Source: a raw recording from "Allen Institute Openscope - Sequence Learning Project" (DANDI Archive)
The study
Head-fixed mice on a running wheel passively watch three 2 s natural movie clips (A, B, C; greyscale footage of mice) while two-photon microscopy images four visual cortical areas at two depths each. Random-order sessions come before and after training with the fixed sequence A-B-C.

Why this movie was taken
It is one of many recordings collected to compare activity across areas and sessions, not chosen for its content. This is a random-order session after three recorded training sessions, 28 min in. Awake female mouse 687158, 133 days, Cux2-CreERT2;Camk2a-tTA;Ai93(TITL-GCaMP6f); lateromedial area (LM), 169 µm deep. GCaMP6f in upper-layer excitatory neurons brightens when a cell fires. Left: fluorescence, fixed contrast. Right: same field as dF/F over each pixel's clip median, 0% black to +50% white, more smoothed; decreases are not shown and flickering speckle is noise. 142 frames, 0 to 59.32 s, about 0.42 s apart, each averaging 4 raw frames; 1.21 µm per pixel; motion-corrected by the authors. Onsets (s): grey -1.2, 10.8, 24.8, 26.8, 40.8; A 6.8, 18.8, 28.8, 32.8, 46.8; B 8.8, 20.8, 36.8, 44.8, 48.8, 50.8, 54.8; C 0.8, 2.8, 4.8, 12.8, 14.8, 16.8, 22.8, 30.8, 34.8, 38.8, 42.8, 52.8, 56.8, 58.8. Recorded running speed is 0 throughout.

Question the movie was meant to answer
Which cells change in brightness, when, and does this relate to the clips, the grey screen or their order?

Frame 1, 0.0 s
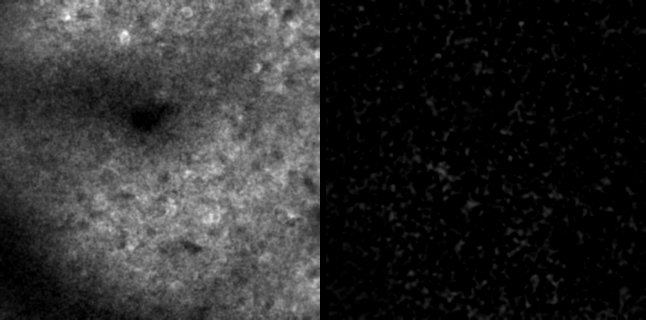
The tissue is upper cortex in LM, a higher visual area that receives strong input from V1. At 169 µm the labelled cells should be layer 2/3 pyramidal neurons. Each spike opens voltage-gated calcium channels, and calcium binding brightens GCaMP6f within about a hundred milliseconds; the signal then fades over several hundred, so a burst should outlast one 0.42 s frame. The indicator is normally kept out of the nucleus, which explains the ring-shaped somata scattered above and below the dark central zone. The haze between them is neuropil, the mixed dendrites and axons of many labelled cells. Small dark gaps are probably unlabelled cells or capillaries, and the broad dark zones are probably shadows of surface vessels, where activity will be harder to detect.

The experiment probes whether particular neurons fire to particular clips, to the grey screen, or to their order, in a mouse already trained on A-B-C but now seeing random order.

The mouse is still, and the screen has been grey for 1.2 s. The population is near baseline: no soma stands out in dF/F, and two faint patches below the central shadow barely exceed the speckle, so they may be weak local activity or noise. Bright rings at rest reflect indicator level as well as calcium, so they do not by themselves mark firing cells. Clip C starts at 0.8 s.

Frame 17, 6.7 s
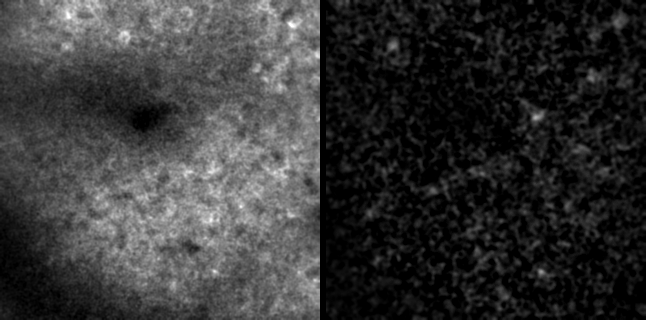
Two layer 2/3 neurons respond repeatedly and sparsely to clip C. One lies on each side of the tissue above the central shadow, and both brighten within the first 0.6 s of all three C's (1.3, 3.4 and 5.0 s), returning near baseline before each clip ends. Synaptic drive from an early part of the clip probably triggers a short burst of spikes each time. The right cell peaks at about 65 to 75% over baseline in every C, whereas the left falls from about 95 to 65 to 47%, so adaptation or a drifting gain may act on the left cell but not on its partner. At 5.5 s, 0.7 s into the third C, both are already decaying, and haze is low across the field.

Other cells are less consistent: a soma at the top flashes at 4.2 s, and two right of the shadow brighten at 4.6 s, late in the second C, but not at the matching point at 6.7 s.

Only C has played, so these two could prefer its content or any clip onset. A, at 6.8 s, then B will help separate these.

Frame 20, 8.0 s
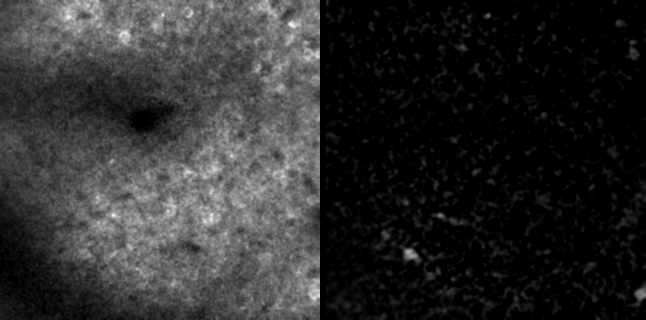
Clip A recruits a different, brief and staggered set of layer 2/3 neurons. About 0.4 s after onset (7.2 s), two somata brighten strongly, one below the central shadow and one to its upper right; by 7.6 s the first is weak and the second is gone, as expected from a few spikes rather than sustained firing. A cell near the upper right corner peaks at 7.6 s, with a fainter one at lower left, then two others, lower left and at the lower right edge, brighten at 8.0 s. Different cells probably follow successive features of the clip, but one showing cannot exclude spontaneous firing.

Both C-responsive neurons stay at baseline through A, which argues against a generic onset response. The early-A cell at upper right lies only about 12 µm from the right C-responsive neuron, so close neighbours can follow different clips; the 7.6 s burst is a third cell, nearly 50 µm away.

Haze is lower across the field by 8.0 s, probably reflecting less neuropil activity, as the tissue shows no shift. Clip B starts at 8.8 s.

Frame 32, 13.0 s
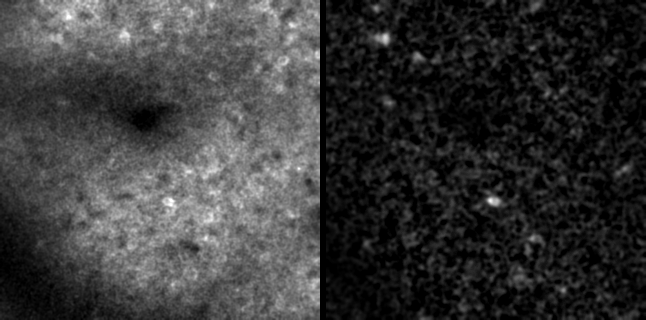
Clip B evokes little somatic activity. No cell stands out 0.9 s into it, and only a weak soma below and right of the shadow appears at 10.5 s, late in the clip. Both C-responsive neurons stay at baseline throughout, including 0.5 s in (9.3 s), so after failing in A and B alike they are more likely following C itself than any clip onset.

Layer 2/3 firing continues without a movie. A cell near the lower right corner is bright at 11.4 s, 0.6 s into grey, and another at upper right at 12.2 s; each is gone 0.8 s later. The first could be a response to the clip ending, the second is probably spontaneous, but one grey period cannot tell.

At 13.0 s, 0.2 s into C, the left C-responsive neuron is active again, at about a third over baseline, with another soma bright below the shadow. The left cell was at background late in grey and brightened this early in previous C's, so fast visual drive is likely; the right one is not clearly active.

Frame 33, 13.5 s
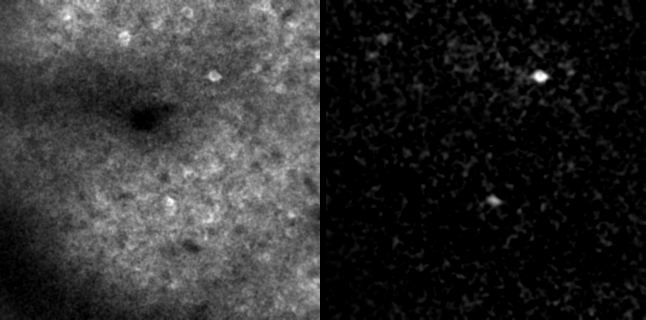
A layer 2/3 neuron to the upper right of the central shadow has just fired. Its soma was at background at 13.0 s and is strongly bright at 13.5 s, 0.7 s into clip C, so it probably fired a short burst within the last half second. It is not the right early-C neuron, which lies about 85 µm away and has stayed silent in this C, nor the early-A cell, which is also far off. With one burst, a preference for C and spontaneous firing are equally possible.

The soma below the shadow is dimming, as expected when calcium is cleared after spiking slows or stops. The left early-C neuron has also faded, from about 34 to 21% over baseline, so it answered this C early but weakly, and without its partner. The first C also followed grey and drove both strongly, so the drive or gain of these cells varies from showing to showing.

Haze has dropped, especially below the shadow, as it did 0.7 s into the third C. Brief neuropil quieting is the likely reading, since the resting cells keep their place and outline.

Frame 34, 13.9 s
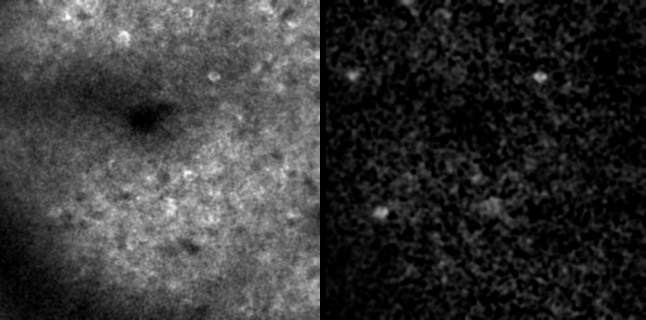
Activity is passing to other layer 2/3 cells as clip C moves on. The upper-right neuron has fallen from strongly bright to moderate in 0.4 s, so its burst has probably ended and the remaining signal is GCaMP6f unbinding calcium as pumps clear it. The left early-C neuron is back at background, and the soma below the shadow is now only a faint, spread-out patch.

Two other somata have brightened since 13.5 s, one near the left edge beside the shadow and one at lower left, so both probably fired a few spikes by 1.1 s into C. They could be following a later feature of the clip, but spontaneous firing is equally possible on one showing. The lower-left cell is not the one that brightened 1.2 s into A, which lies about 60 µm away.

Haze has rebounded, most clearly below the shadow, making the 13.5 s dip brief. The resting cells show no change of focus, so a short fall and return of neuropil activity is the better explanation, whether or not the clip caused it.

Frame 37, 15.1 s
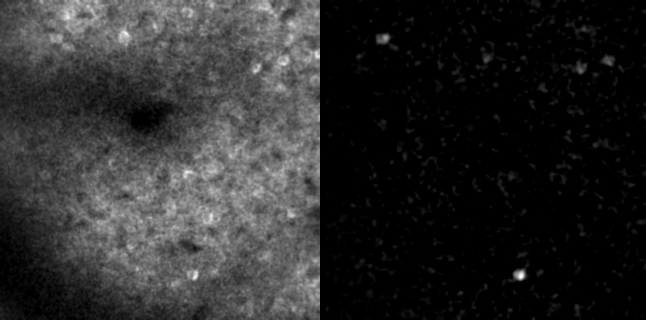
Late clip C engages a further set of layer 2/3 neurons, and the C that begins at 14.8 s drives the early-C pair again, though weakly. A soma below the central shadow fired strongly by 14.3 s, 1.5 s into the clip, while the upper-right neuron fell to background. It was still bright at 14.7 s and gone at 15.1 s, consistent with one short burst and calcium clearance. At upper left, one soma is bright at 14.7 s and faint by 15.1 s, when its close neighbour, the left early-C neuron, has brightened; cells under 20 µm apart thus prefer different moments. A lower soma, bright from 14.7 s, stays bright across the boundary, probably through renewed spiking or slow decay.

At 15.1 s, 0.3 s into C, the right early-C neuron is also modestly active, as is a second cell near it. The pair reaches only a quarter to a third over baseline, far below the first C's.

Haze drops across the field again, this time earlier than the 0.7 s of previous C dips, which weakens clip-locked quieting.

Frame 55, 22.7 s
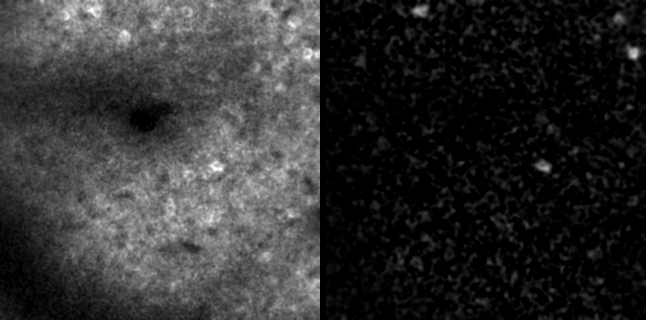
A layer 2/3 neuron below the shadow answers the start of clip A again, while firing elsewhere stays sparse and keeps changing hands. The lower soma that stayed bright into the C at 14.8 s is silent by 16.4 s, so its calcium has cleared. The next C barely engages the early-C pair: only the left cell shows a faint rise 0.4 s in.

At 18.9 s two somata are bright. The one below the shadow is the early-A cell of 7.2 s; it brightens as A starts, is stronger at 19.4 s, 0.6 s in, and is at background by 19.8 s, so early-A drive is likely. Its upper-right companion stays silent. The upper-left one already glowed at 18.5 s and also fired late in the C at 12.8 s, so it probably follows the end of C. A different soma below the shadow fires strongly 1.4 s into A and is gone by 21.5 s.

B is not as ineffective as its first showing suggested: 1.9 s in, cells near the upper right edge, at the top, and below and right of the shadow are active. The last lies about 60 µm from the late-B cell of 10.5 s, so it is not a recurrence.

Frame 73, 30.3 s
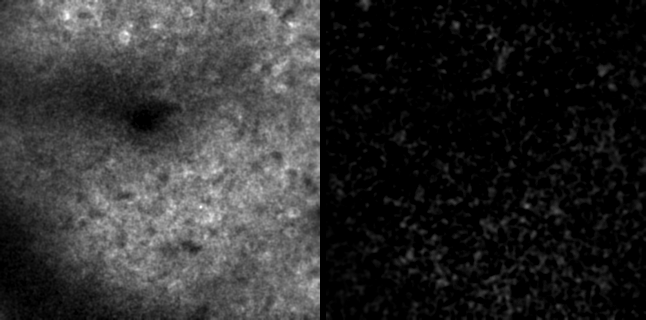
The layer 2/3 population falls quiet as grey continues, and clip A then recalls the same early-A cells. The late-B cells are silent by 24.0 s, and the C that completes A-B-C here does not engage the early-C pair at all. Grey is not silent at first: two small spots persist at 25.2 s, and at 25.7 to 26.1 s, about 1 s into grey, several other somata fire, at the top, right and lower left. Without a clip this is probably spontaneous or a delayed response to the change. The lower-right cell seen 0.6 s into the earlier grey is not among them, which weakens an end-of-clip response for it. From 26.5 to 27.8 s no soma stands out and haze is very low, as expected when visual drive to the neuropil is lost.

At 29.0 s, 0.2 s into A, haze has risen and three somata are bright: below the shadow, upper right and at the right edge. The first two are the early-A pair of 7.2 s, matching within about 3 µm, so fast visual drive is likely. By 30.3 s only a faint upper-right patch remains, and the strong response 1.4 s into the previous A does not recur.

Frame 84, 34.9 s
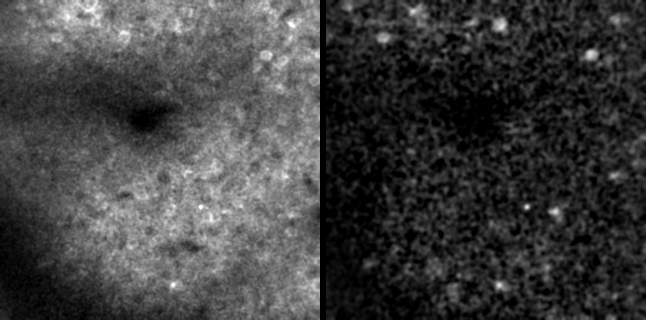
Clip A again draws brief firing from a small set of layer 2/3 neurons, now weakly. At 33.2 s, 0.4 s into A, the early-A pair below the shadow and at upper right rises by only about 15 to 25%, and a lower-right soma, also active early in the previous A, is stronger; most have faded by 34.1 s. The pair has now fired at this point in three of four A's, and its lower member in all four. At 33.7 s, 0.9 s in, a lower-left soma fires that also fired 0.6 to 0.8 s into A at 7.6 and 29.4 s, so it probably follows a slightly later feature.

The C at 30.8 s recruits little: single spots near the lower right at 0.3 and 1.2 s. The early-C pair stays near baseline throughout, so C does not drive it every time.

At 34.9 s, 0.1 s into C, many somata are bright together, including the left early-C neuron and a cell at upper right near the early-A cell. Haze rises by about a tenth across the field while the tissue holds still, so late-A firing or an arousal-related volley of network activity is likelier than refocusing.

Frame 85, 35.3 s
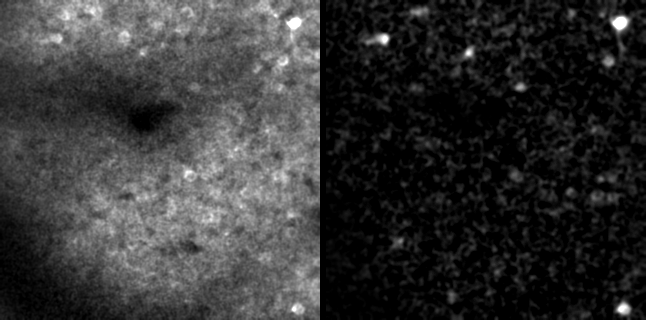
Early clip C drives the left early-C neuron and, more weakly, its right partner. By 0.5 s into the clip the left cell, already modestly bright at 34.9 s, reaches about 55% over baseline, and the right one about 32%. The brightest cell in the field is a third one, near the upper right corner and nearly 50 µm from the right early-C neuron; it has gone from barely above background to strongly bright, and a thin process below its soma has brightened too. A strong burst probably opened calcium channels in the soma and, as spikes spread back, in a dendrite. This corner cell also fired 0.8 s into the first A, so it is not evidently C-specific.

Smaller signals appear at the top and to the shadow's upper right. A lower-right corner cell is bright too, but it also fired in grey at 11.4 s, so it does not need a clip.

Several cells bright at 34.9 s are now silent or dimmer, and haze has fallen with the tissue in place, so the field-wide surge has largely ended.

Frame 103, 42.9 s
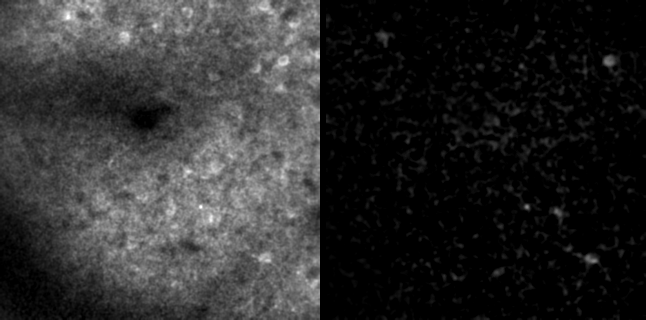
Layer 2/3 firing stays sparse, with different cells active during each clip, and falls almost silent as grey continues. Late in C (36.6 s), the early-C pair is at background and only one soma near the upper right edge is active. It fired strongly at 36.2 s and fires again 1.9 s into B (38.7 s), as it did late in the B at 20.8 s, so its tuning is not to one clip. At 37.9 s, 1.1 s into B, a neuron right of the central shadow fires strongly, with others at the right edge, below the shadow and at lower left; it did not fire at this point in earlier B's.

At 39.1 s, 0.3 s into C, several upper-right cells are modestly active, the right early-C neuron among them, but the left one stays silent. One soma at the top is bright at 40.4 s, late in C, and a few more fire as C gives way to grey.

Grey nearly silences the field at 41.7 s, consistent with lost visual drive, but haze was also very low during C at 36.6 s, so low haze is not specific to grey. At 42.9 s, 0.1 s into C, both early-C cells are already faintly bright, having been at baseline at 42.5 s, so C probably drove them.

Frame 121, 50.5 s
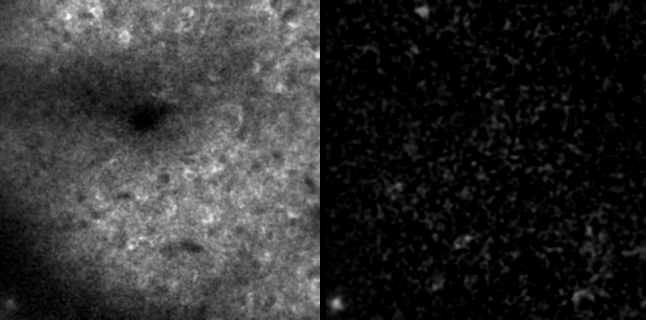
Layer 2/3 neurons fire in brief, changing groups that recur at similar points within a clip. At 43.3 s, 0.5 s into C, both early-C cells fire strongly together, about 55 to 65% over baseline. At 44.2 s, 1.4 s in, a neuron at the left edge is strongly active and one just below the central shadow less so. The left-edge cell also brightened weakly 1.2 to 1.7 s into four earlier C's (2.1, 6.3, 18.1 and 40.0 s), so it probably follows a mid-clip feature; the cells of 13.9 and 14.3 s lay elsewhere.

B drives different cells. A right-edge neuron is intensely bright at 45.4 s, 0.6 s in, while the early-C pair is quiet, further evidence against a generic onset response. At 46.7 s, as B ends, a lower soma fires strongly, probably with calcium entering its dendrites, and a lower-right cell fires with it.

A at 46.8 s recalls its own cells: the early-A pair at 47.1 s, the lower member now in its fifth A of five, then lower-left somata from 47.5 to 48.4 s.

The start of the next B (49.2 s) is almost silent, so low activity is not specific to grey. By 50.5 s the lower soma is faintly up.

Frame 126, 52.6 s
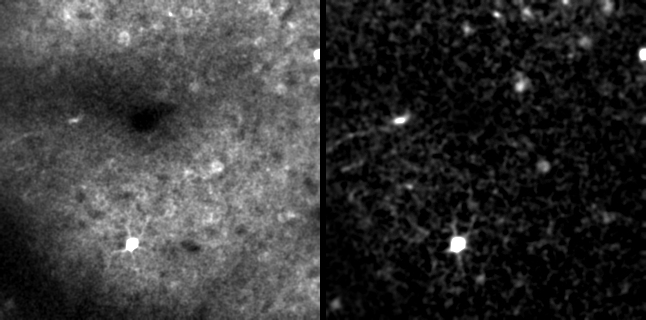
A lower layer 2/3 pyramidal neuron fires two strong bursts, each around the end of a clip B. It was faint at 50.5 s, 1.7 s into B, and at 50.9 s, just as the next B starts, its soma and radiating dendrites are bright. It is near baseline at 52.2 s, then soma and dendrites light up again at 52.6 s, 1.8 s into that B. The drive probably comes from B's last moments, or from its disappearance. The lower soma active at 46.7 s is this cell, so the faint 50.5 s signal looks like a sample taken just before its burst. Dendritic signal has mostly gone by 51.3 s, while the soma fades only at 51.7 s; faster clearance in thin processes could explain this, although the soma saturates the display, which hides its own first decline.

Other cells fire in turn: the lower-right neuron of 46.7 s joins the first burst (50.9 s), then upper-right and right-edge cells are bright by 52.2 s, one with a bright process. At 52.6 s a soma below and right of the shadow fires as it did late in the B at 20.8 s, and a short neurite segment beside the shadow lights up.

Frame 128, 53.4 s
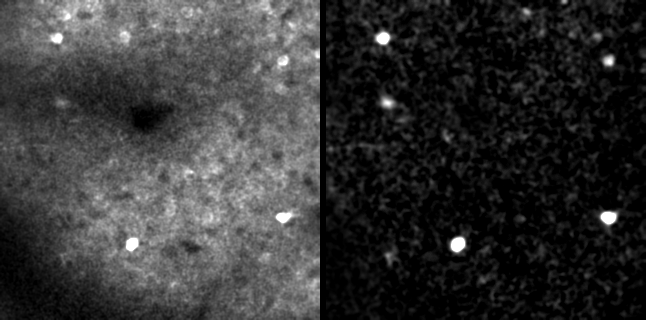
Clip C begins at 52.8 s, and the population changes from end-of-B firing to an early-C pattern. The lower pyramidal neuron still has bright dendrites at 53.0 s but only a bright soma at 53.4 s, as after its last burst. The lower-right neuron, nearly silent at 52.6 s, lights up by 53.0 s with long dendrites, which also fade before its soma. It is the cell active at 46.7 and 50.9 s, so it has now fired around the end of three B's in a row alongside the lower neuron, and end-of-B drive is likelier than a C response.

The early-C pair brightens by 0.2 s into C, with a further cell just above the right member; at 0.6 s both pair members remain strong while the extra cell fades. Both sit within a few micrometres of their places in the first C's. The left cell's early firing has now followed grey, A, B and C, favouring C itself over carry-over. The neurite beside the shadow goes quiet, and a soma near it fires strongly at 53.4 s; it was also weakly active early in the C's at 0.8, 12.8 and 42.8 s, so it is probably a third early-C cell.

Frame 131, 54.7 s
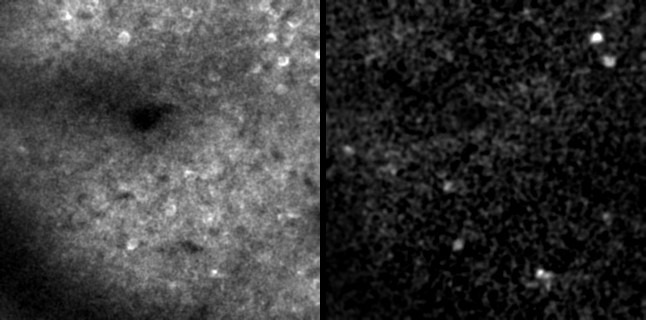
Clip C moves on to a mid-clip group of layer 2/3 neurons, while the early-C pair falls. The left early-C soma dims by 53.9 s and is nearly gone at 54.3 s, as expected after one short burst. At 54.3 s, 1.5 s into C, the left-edge neuron fires strongly, with a weaker spot beside it and another just below the central shadow. The left-edge and below-shadow cells were also active together 1.4 s into the C at 42.8 s, and the left-edge cell fired more weakly at this stage of four earlier C's, so drive from a mid-clip feature is well supported.

The lower pyramidal soma fades slowly, still bright at 54.3 s and moderate at 54.7 s, probably because its large calcium load takes longer to clear or a few spikes continued.

At upper right, the early-C cell falls to about 15% over baseline at 53.9 s, then rises to 32 and 38% by 54.7 s, late in C, when its neighbour about 30 µm away fires more strongly. With the tissue in place, renewed firing is the likely cause, so this cell is not purely an early-C cell. A cell near the bottom also brightens.

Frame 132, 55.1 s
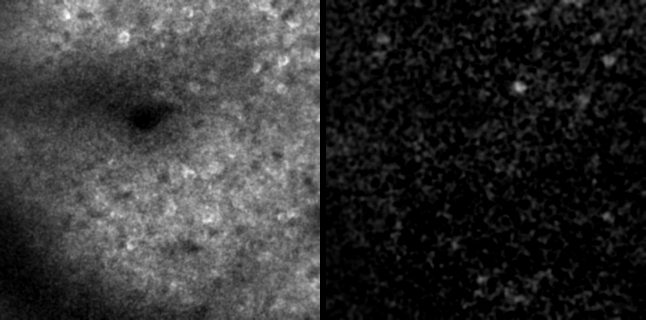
The late-C group of layer 2/3 neurons falls almost silent as clip B replaces C at 54.8 s. By 0.3 s into B, the brighter upper-right neuron has dropped from strong to barely above background, and its neighbour, the right early-C cell, is dimmer but still visible. The left-edge, below-shadow and near-bottom cells are lost in the speckle. Their bursts have probably ended, leaving GCaMP6f to release calcium as pumps clear it. Haze falls with them, while resting cells keep their outlines, so the neuropil is probably quieting too.

One neuron above and to the right of the central shadow brightens moderately from background, so it probably fired a few spikes around the clip change. It is the cell that lit up with a bright process 1.4 s into the previous B, and it was also active 0.5 s into the C at 34.8 s, so its firing is not locked to one moment of one clip. The field was almost silent 0.4 s into the B at 48.8 s, so a reliable early-B response is not established. A faint patch at the left early-C site is too weak to interpret.

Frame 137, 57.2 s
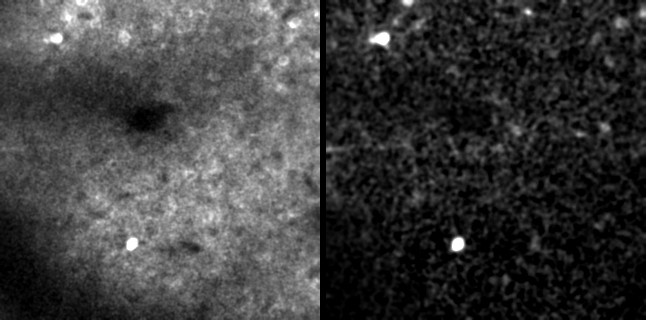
The lower pyramidal neuron fires another strong burst as clip B ends, its fourth in as many B's since 46.7 s. It is near baseline 1.6 s into B (56.4 s), then its soma and radiating dendrites are bright at 56.8 s, at the change to C. The lower-right neuron fires with it again. Dendritic signal has mostly gone by 57.2 s while the soma stays bright, as before. These B's followed A, B or C and gave way to A, B or C, so the cell seems to follow the end of B rather than the order of clips. It did not fire at the ends of the three earlier B's, so its reliability or gain has changed within the minute.

Before this, the population is almost silent, with only weak, brief patches through B, further evidence that low activity is not specific to grey.

The left early-C neuron, at background at 56.8 s, fires strongly by 57.2 s, 0.4 s into C, with a bright process or neighbour beside it. Its right-hand partner reaches only about 16% over baseline, so the two can respond separately. Upper-right and lower-right cells bright at the clip change are already fading.

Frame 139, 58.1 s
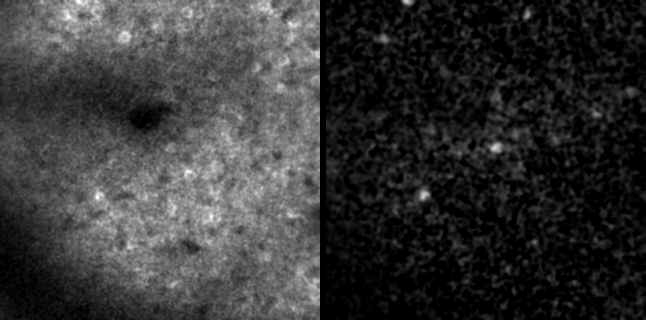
Clip C again hands activity from the left early-C neuron to other cells. Its upper-left soma, strong at 57.2 s, has dimmed by 57.6 s and is only faint at 58.1 s, as expected once a short burst ends and its calcium is cleared. The process or neighbour attached to it fades over the same frames.

Below the central shadow, a soma is modestly active at 57.6 s and clearer by 58.1 s, 1.3 s into C, when a lower-left soma also appears from background. These do not repeat the earlier mid-C group: the below-shadow soma lies about 25 µm from the one that fired at 44.2 and 54.3 s, and the left-edge neuron is silent. The same stretch of C can therefore pass with its usual cells quiet and others active, so mid-clip responses are unreliable from showing to showing.

The lower pyramidal neuron is faint by 57.6 s and near baseline at 58.1 s, faster than after its previous burst. That slower fade therefore probably involved more calcium or continued spikes.

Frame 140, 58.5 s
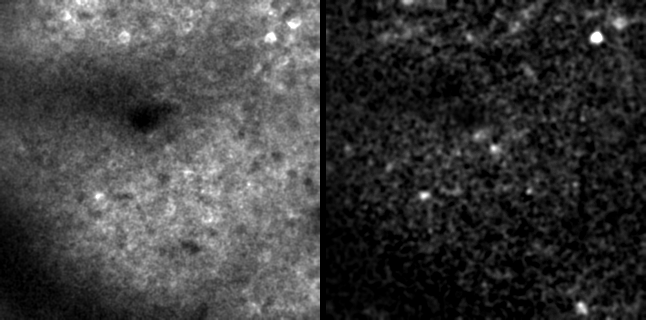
A late-C neuron at upper right fires again near the end of clip C. By 1.7 s into the clip, its soma has gone from background to the brightest in the field within 0.4 s, so it probably fired a strong burst. It fired at the same stage of the previous C (54.7 s), but there its companion was the right early-C cell; now the active neighbour is the corner cell, and the early-C cell is at baseline. A soma near the bottom at lower right has brightened too, away from the one that did so at 54.7 s. One cell, not a fixed group, thus recurs late in C. Both C's followed B, so an effect of order is not excluded; earlier C's lacked this response, and the cell also fired at the start of C at 53.0 s.

The below-shadow and lower-left somata of 58.1 s remain bright but little changed, and the mid-C cell just above the former brightens late, as the left-edge neuron stirs faintly. Haze is high across the field, probably from raised neuropil activity.

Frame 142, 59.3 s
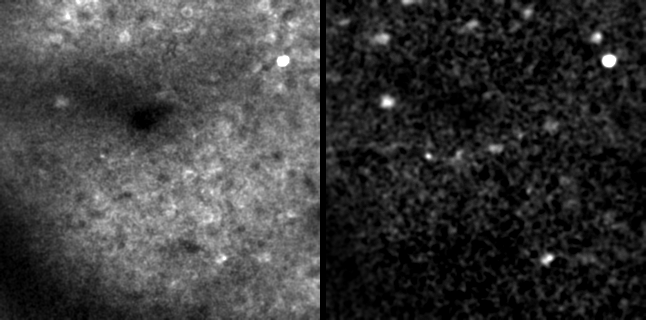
Clip C restarts at 58.8 s, and activity passes from a late-C neuron to its early-C neighbour at upper right. The late-C soma stays bright 0.1 s into the new clip, then fades to moderate as calcium clears. The right early-C soma, just below it, brightens at 58.9 s and by 59.3 s, 0.5 s in, is the brightest in the field at about 60% over baseline, so it probably fired a strong burst. Both are visible together, as they were at 54.7 s, which confirms two cells about 30 µm apart with different preferred moments.

The left early-C neuron is only moderate, at about a third over baseline, so the pair's balance has reversed since 57.2 s. A soma beside the shadow's left part fires strongly; it is the third early-C cell of 53.4 s. One at lower right has no clear earlier match. The mid-clip lower-left soma is silent and the below-shadow one fainter.

This C follows C, and the previous two followed B, so early-C firing tracks content more than order, with a strength that varies between showings.

